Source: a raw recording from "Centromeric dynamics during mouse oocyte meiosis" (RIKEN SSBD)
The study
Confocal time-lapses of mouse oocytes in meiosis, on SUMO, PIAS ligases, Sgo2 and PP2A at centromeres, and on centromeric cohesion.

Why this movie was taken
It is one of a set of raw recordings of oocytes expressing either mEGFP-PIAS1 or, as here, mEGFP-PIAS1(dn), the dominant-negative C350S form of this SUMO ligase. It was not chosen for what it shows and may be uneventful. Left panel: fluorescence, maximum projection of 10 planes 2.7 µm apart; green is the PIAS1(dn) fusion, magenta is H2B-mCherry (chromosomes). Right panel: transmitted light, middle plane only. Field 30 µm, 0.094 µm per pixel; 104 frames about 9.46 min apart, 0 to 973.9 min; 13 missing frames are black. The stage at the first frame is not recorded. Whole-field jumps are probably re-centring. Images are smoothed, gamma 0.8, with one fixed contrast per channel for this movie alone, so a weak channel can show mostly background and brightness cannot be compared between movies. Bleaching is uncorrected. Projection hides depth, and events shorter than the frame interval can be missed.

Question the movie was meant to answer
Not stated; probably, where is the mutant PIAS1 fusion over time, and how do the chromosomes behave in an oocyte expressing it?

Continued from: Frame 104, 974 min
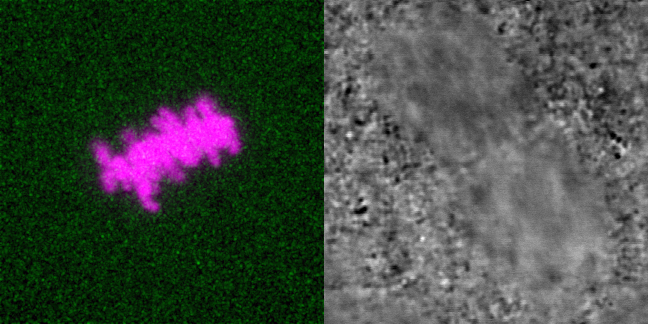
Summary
A mouse oocyte divides twice without re-forming a nucleus. It separates homologues first and keeps sister chromatids paired for a later division. Here the germinal vesicle broke down between 19 and 38 min, probably as CDK1 activated. The nucleolus vanished from view, and nuclear PIAS1(dn) fell almost to background. The bivalents gathered by 47 min, then spread to about 19–20 separable bodies by 95 min. From about 227–255 min many stretched in parallel, probably as homologous kinetochores were pulled toward opposite poles while crossovers held them together. Alignment remained loose, yet homologues separated between 492 and 511 min, presumably after separase cut arm cohesin. A polar body was budding at 567 min, and a continuous border separated it by 586. The retained chromosomes loosened at 577 min and formed a metaphase II plate by about 634. That plate tilted and turned but did not divide through 974 min, consistent with metaphase II arrest and retained centromeric cohesion. Meanwhile cytoplasmic PIAS1(dn) rose about fivefold between 331 and 823 min, then levelled off, probably because the oocyte kept making it.

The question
The movie answers this partly. For location, 0 min shows PIAS1(dn) filling the nucleoplasm and depleted over the nucleolus; after 28–38 min only diffuse cytoplasmic signal remains, first falling, then rising. Chromosomes never stand out from the cytoplasm around them (0.9–1.1 times its signal at 180, 369, 492, 548, 823 and 974 min). Dilution is not the whole reason, since the enrichment stays absent as the cytoplasmic pool grows. In three recordings of mEGFP-PIAS1 from the same set, chromosomes do become brighter than the cytoplasm, about 1.4 to 3.5 times, and one shows discrete spots on separated chromosomes. The mutant therefore probably binds chromosomes less, though a small centromeric pool could still be hidden. For chromosomes, 492–511 and 567 min show anaphase I, and 634–974 min a sustained metaphase II plate, so this cell's expression did not block progression. Without an uninjected control or a centromere or SUMO label, it cannot show whether the mutant altered timing, alignment or cohesion, or actually inhibited the native ligase.

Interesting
1. The mutant stays off chromosomes where wild-type PIAS1 accumulates, and two of the three wild-type oocytes examined had not entered anaphase I by 983 min, whereas this one and two other PIAS1(dn) oocytes did by 511. Perhaps ligase activity itself holds PIAS1 on chromosomes, and too much delays anaphase. The localization difference is fairly secure; the delay rests on few cells, and expression levels cannot be compared. Match expression, label SUMO and centromeres, and test whether blocking SUMO attachment removes wild-type PIAS1.

2. Homologues separated without a tight plate at 492 min, whereas metaphase II alignment took about an hour. Other work finds meiosis I little affected by a few misaligned bivalents [PMC3898714], and another PIAS1(dn) oocyte formed a compact band before anaphase, so loose alignment is not a constant effect of the mutant. The contrast within this cell is fairly secure, its cause unknown. Compare uninjected oocytes, with kinetochore and Mad2 labels.

3. Chromosomes compacted into a group at 47 min before spreading by 95. Human and pig oocytes cluster their chromosomes with actin, but mouse oocytes are reported not to form such a cluster [PMC10014578], so this may be passive collapse with the nucleus, or early microtubules. I am confident of the sequence, not of the force. Label actin and tubulin, image faster, and disrupt each acutely with latrunculin or nocodazole.

